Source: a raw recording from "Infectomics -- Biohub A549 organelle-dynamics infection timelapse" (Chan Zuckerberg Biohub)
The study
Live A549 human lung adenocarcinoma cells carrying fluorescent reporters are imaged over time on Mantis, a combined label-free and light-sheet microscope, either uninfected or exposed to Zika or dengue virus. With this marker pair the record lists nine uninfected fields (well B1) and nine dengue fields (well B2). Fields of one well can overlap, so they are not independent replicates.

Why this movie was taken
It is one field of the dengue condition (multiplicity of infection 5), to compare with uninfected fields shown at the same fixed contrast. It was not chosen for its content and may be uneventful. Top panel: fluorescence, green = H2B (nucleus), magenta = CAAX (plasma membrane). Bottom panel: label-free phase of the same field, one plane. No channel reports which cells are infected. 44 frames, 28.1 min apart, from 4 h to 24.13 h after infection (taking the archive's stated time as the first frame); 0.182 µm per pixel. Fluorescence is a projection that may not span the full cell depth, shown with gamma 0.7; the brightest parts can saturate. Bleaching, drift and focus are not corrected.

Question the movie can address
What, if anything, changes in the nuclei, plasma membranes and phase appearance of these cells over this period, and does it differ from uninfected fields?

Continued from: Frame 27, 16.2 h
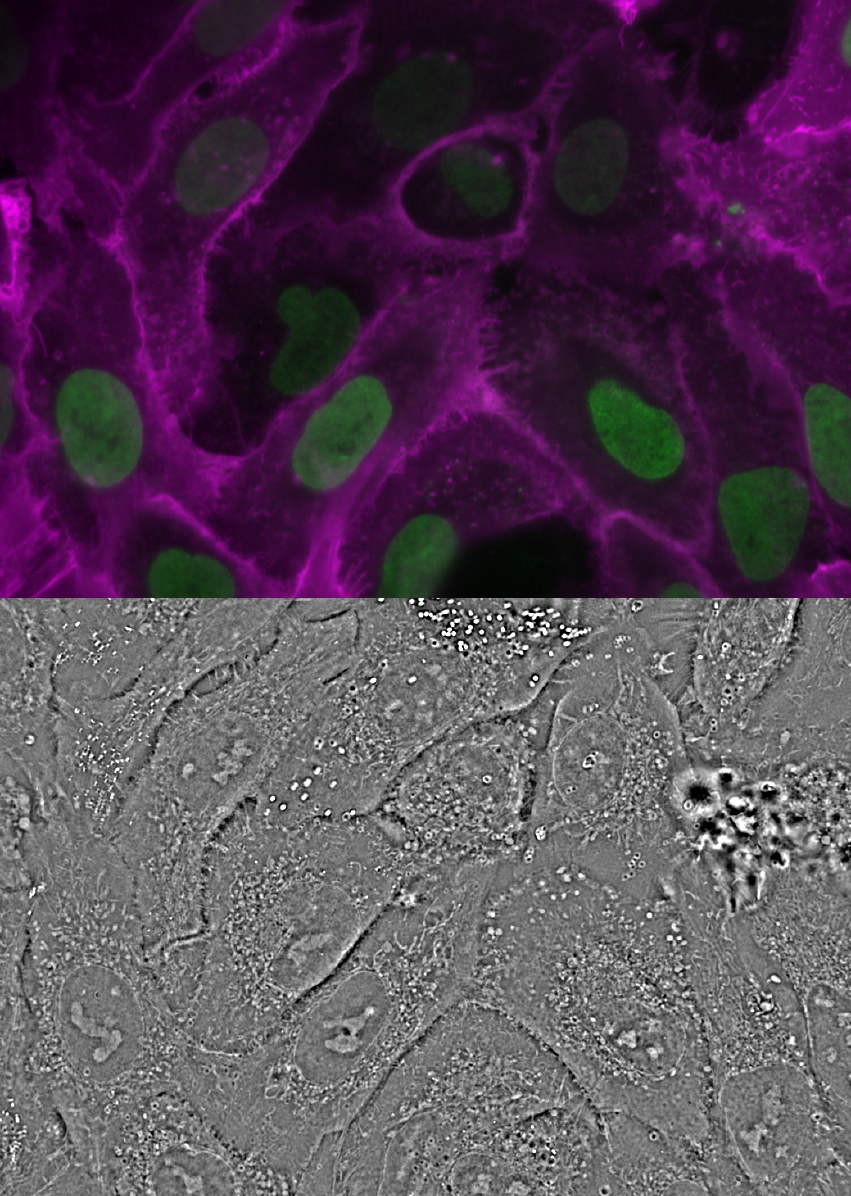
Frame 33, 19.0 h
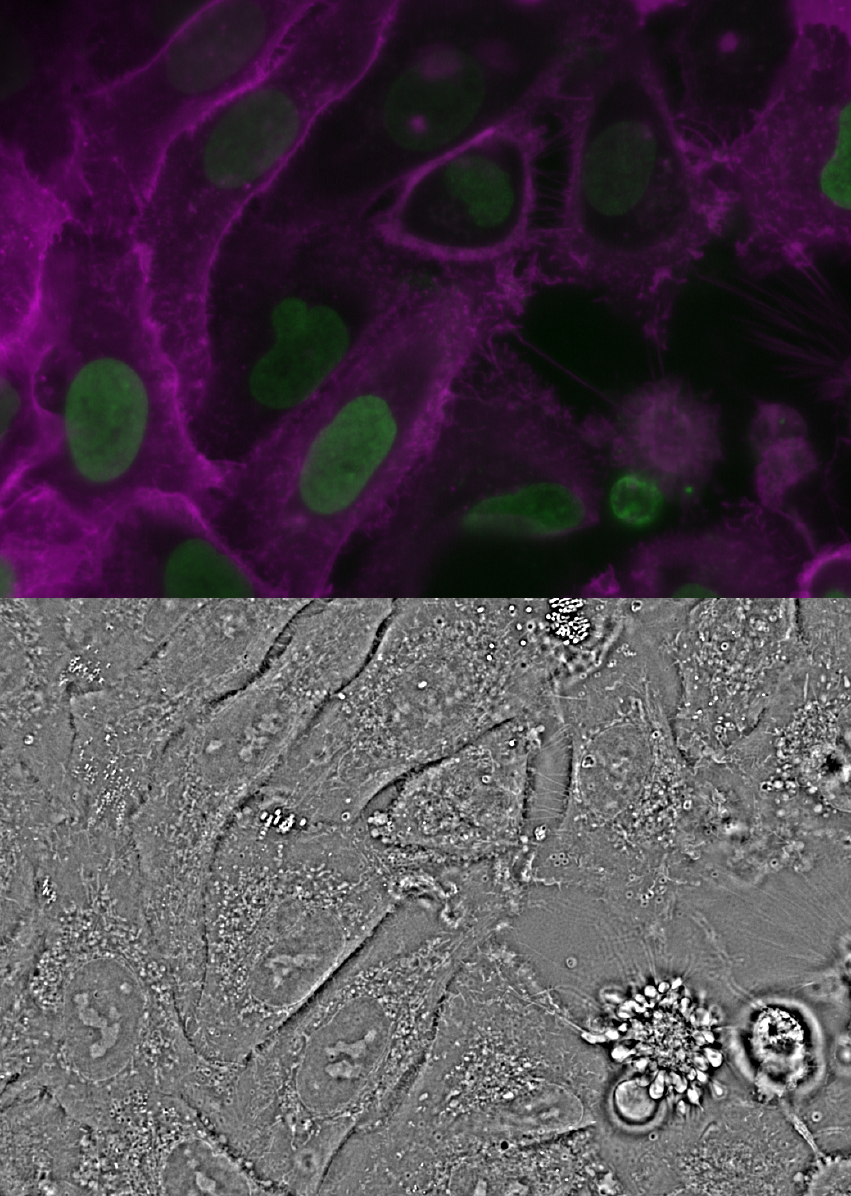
Death now reaches neighbouring cells on the far side of the sheet's new opening. A neighbour of the large-nucleus cell, not the one that recently moved in below it, is flat at 16.6 h. By 17.1 h it has blebbed and its H2B has broken into bright pieces, which round into compact balls by 17.6 h. The large-nucleus cell itself stays flat until 18.0 h and collapses by 18.5 h, leaving taut retraction fibres. By 19.0 h its H2B forms a shell inside a smooth bleb beside the cell body, as chromatin condensed at the periphery would look. Both probably died by apoptosis, with caspases driving contraction and chromatin compaction.

A third neighbour's nucleus leaves view by 19.0 h, leaving a fan of fibres; it may have retracted or died. The vacated area remains uncovered. One of the two paired cells, now triangular, has parted from its partner, with fine tethers between them, while the cell that moved in below keeps a smooth interphase nucleus.

This clustering would fit late dengue toxicity, local death signals or shared light stress, but without an infection marker the cause stays open. The remaining interphase nuclei look intact.

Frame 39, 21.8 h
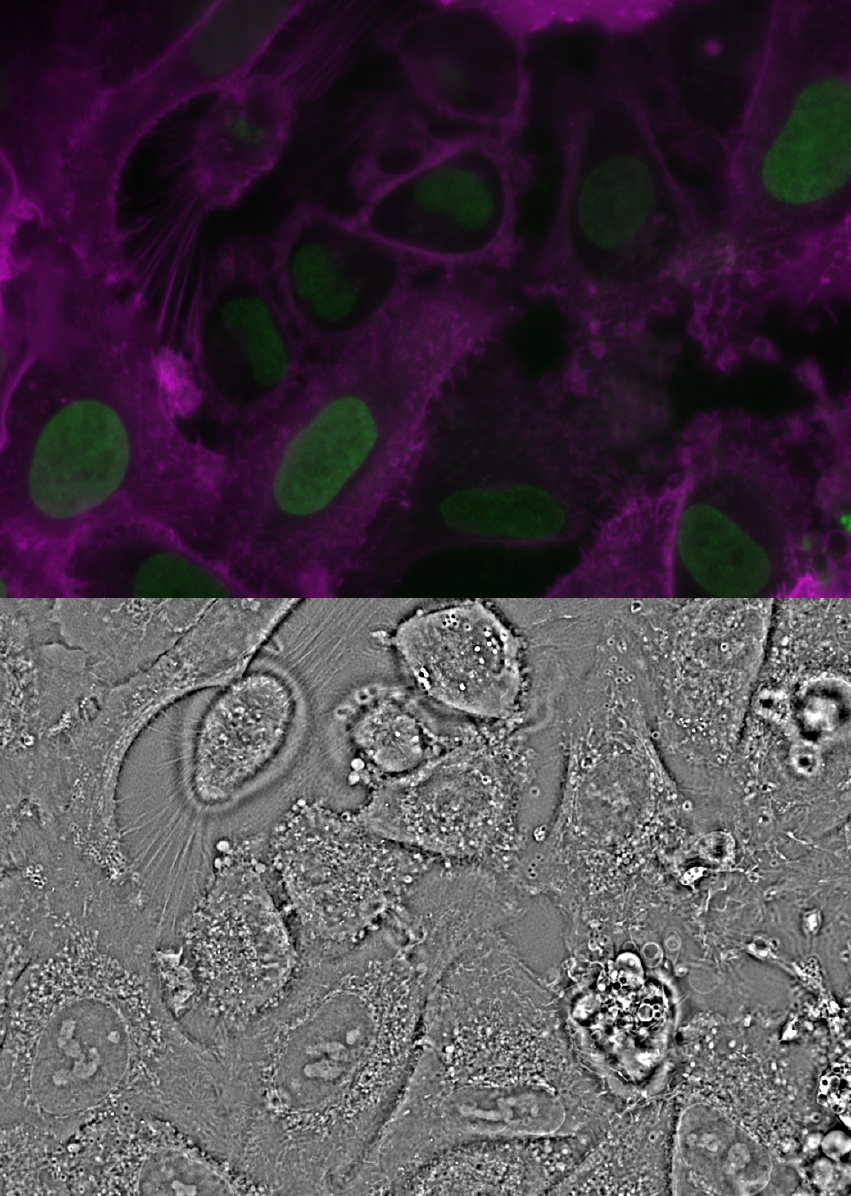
The sheet now divides as well as dies, so these cells have not stopped cycling as a group. The lobed-nucleus cell is still flat, in interphase, at 20.4 h. By 20.9 h it has rounded up, with H2B condensed into a ragged metaphase-like plate and retraction fibres still anchoring it. By 21.3 h two daughters carry separate chromatin masses, and by 21.8 h they are spreading as H2B broadens and dims. Spindle forces and an actomyosin ring would drive this; the bud's inheritance cannot be followed.

A low-reporter neighbour also rounds by 20.9 h and later lies beside a smaller body, but faint H2B leaves division unproven. At 21.8 h the elongated upper-left cell contracts into a smooth oval with compact H2B, more like mitosis than blebbing death.

In the dead large-nucleus cell, the H2B shell breaks up and fades as its blebs become vesicles, perhaps secondary necrosis. Another cell spreads into the vacated area. Infection status remains unknown.

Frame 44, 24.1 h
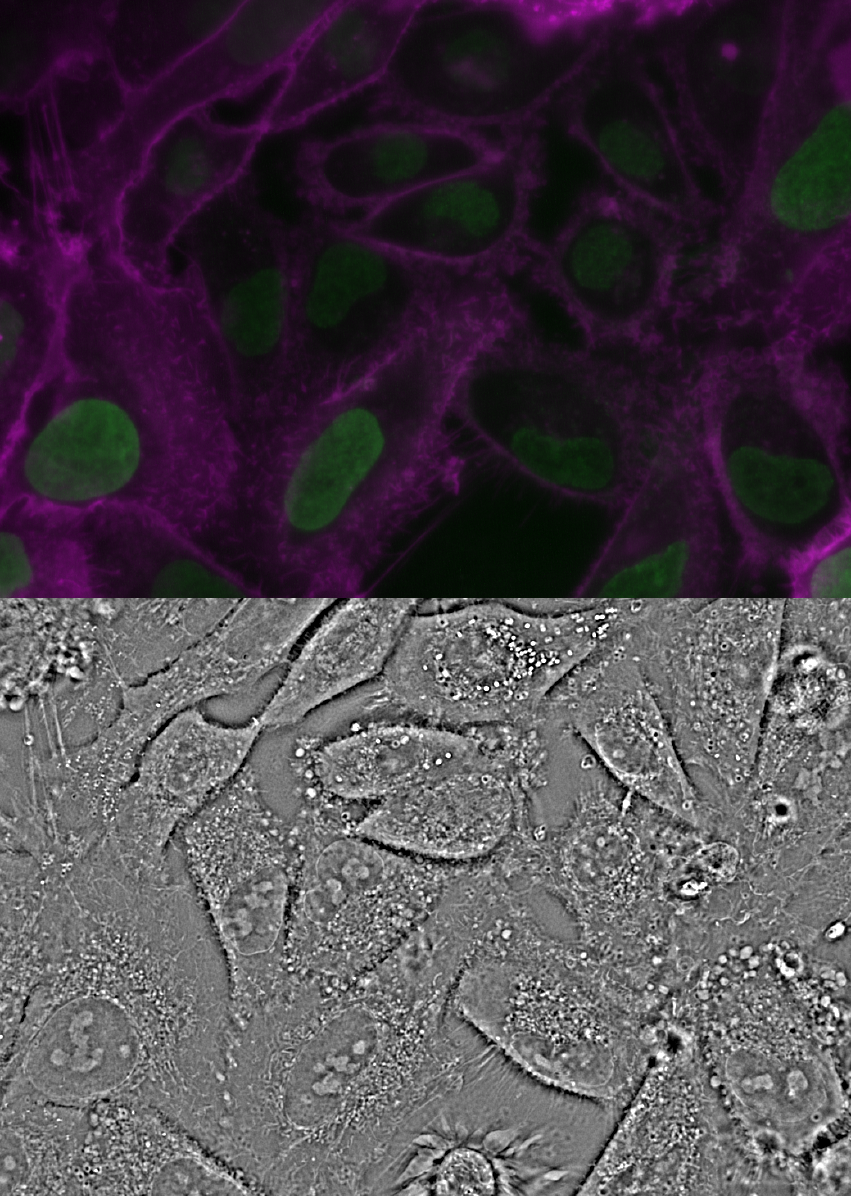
The surviving cells keep completing divisions, so whatever is killing some neighbours has not stopped the cell cycle across the sheet. The oval cell I took for mitotic has become two rounded cells by 22.3 h, which then spread while still touching at a narrow junction. The paired cell that had parted from its triangular partner is flat at 22.3 h, round with condensed H2B by 22.7 h, shows compact chromatin at 23.2 h, and is two daughters by 23.7 h. Its broad retraction fibres probably guided respreading. The low-reporter pair now both flatten with nuclei and droplets, supporting division. Daughters of the lobed-nucleus cell regain clear nucleoli, as resumed rRNA synthesis would produce.

The low-reporter cell at the field's lower margin, flat at 22.7 h, is a smooth ball on retraction fibres from 23.2 h and stays round at 24.1 h. It looks mitotic, but its chromatin cannot be seen. After 23.7 h, its elongated-nucleus neighbour pulls back the facing border and its nucleus indents, probably through contraction.

The dead large-nucleus cell's vesicle mass largely disperses by 22.3 h; detachment or engulfment could explain this. At the left edge, a refractile, blebbed mass with taut fibres suggests another death.

Division also goes on in uninfected fields, so it says little about infection; no channel shows whether the dividing or the dying cells here carry dengue.

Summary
These A549 cells hold a sheet together by balancing protrusion, contraction and contact renewal. From 4.0 to about 12.9 h they stayed in interphase with intact nucleoli, while tails retracted, lamellae spread, borders tightened and refractile, probably lipid, droplets moved within cells. The constricted-nucleus cell then contracted and blebbed by 13.4 h, and its H2B later appeared as compact fragments. A second blebbed mass with H2B bodies stood at the field edge by 14.8 h. A neighbour of the large-nucleus cell followed by 17.1 h and the large-nucleus cell itself by 18.5 h; all were probably apoptotic. Survivors spread into the vacated ground and also divided: the lobed-nucleus cell separated two chromatin sets by 21.3 h, an upper-left oval cell became two by 22.3 h, one of the paired cells became two by 23.7 h, and a low-reporter pair probably arose by division. Another low-reporter cell rounded at 23.2 h. By 24.1 h a blebbed mass at the left edge suggests another death. Death, spreading and division together left a looser, partly renewed sheet.

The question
Nuclei stay largely interphase until the deaths from 13.4 h and the mitoses at 20.9–23.7 h. CAAX borders go from broad and ruffled (4.0 h) to thinner and tauter (10.6 h), then retract around dying or dividing cells. Phase shows blebbing and rounding, fewer conspicuous droplet clusters, and coarser granularity in some late cells. Compared with uninfected fields, the clearest difference is blebbing death. Three uninfected fields show rounding and division but no cell that blebs and breaks up over the same hours, whereas two other dengue fields each show several, from about 13.4 h in one and 17 h in the other. Division and dimming do not separate the conditions: H2B falls by about two-thirds by 8.2 h here and by half to two-thirds in two uninfected fields, so bleaching probably dominates. This links late death to the dengue well. With one well per condition, possibly overlapping fields and no infection marker, it does not show that any particular cell died of dengue.

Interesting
1. Four probable deaths occurred close together within about five hours. In other work on dengue-infected A549 cells, death was still limited at 24 h, and cleaved caspase-3 rose by 48 h (PMC7766445), so these would be early. They could mean infection at this dose, death signals passing between neighbours, or virus adding to light stress; light alone is less likely because uninfected fields imaged alike did not bleb. I am confident of the clustering and the contrast between wells, not of the cause. Caspase reporters, post-imaging dengue staining, more wells, and unilluminated infected wells would separate these.

2. At 24.1 h two cells have nuclei indented on the side facing granular cytoplasm. Flaviviruses can reorganise perinuclear ER and cytoskeleton, but lobed and indented nuclei are also present in an uninfected field, so ordinary contraction or a large Golgi is at least as likely. Confidence in a viral cause is very low. Staining for dsRNA, NS3, ER and vimentin, with indentation scored in both conditions, would test this.

3. Bright droplets around the lobed nucleus fell from about 80 at 4–5 h to about 30 by 12 h, well before it divided, while those in the cell above held steady until about 16 h. They may have been consumed, as dengue-induced autophagy of lipid stores does elsewhere (PMC3185800), used for growth, or moved out of the phase plane. The loss from view is clear; consumption is uncertain, and the cell's infection status is unknown. BODIPY volume imaging with lipophagy inhibitors, in both conditions, would tell.

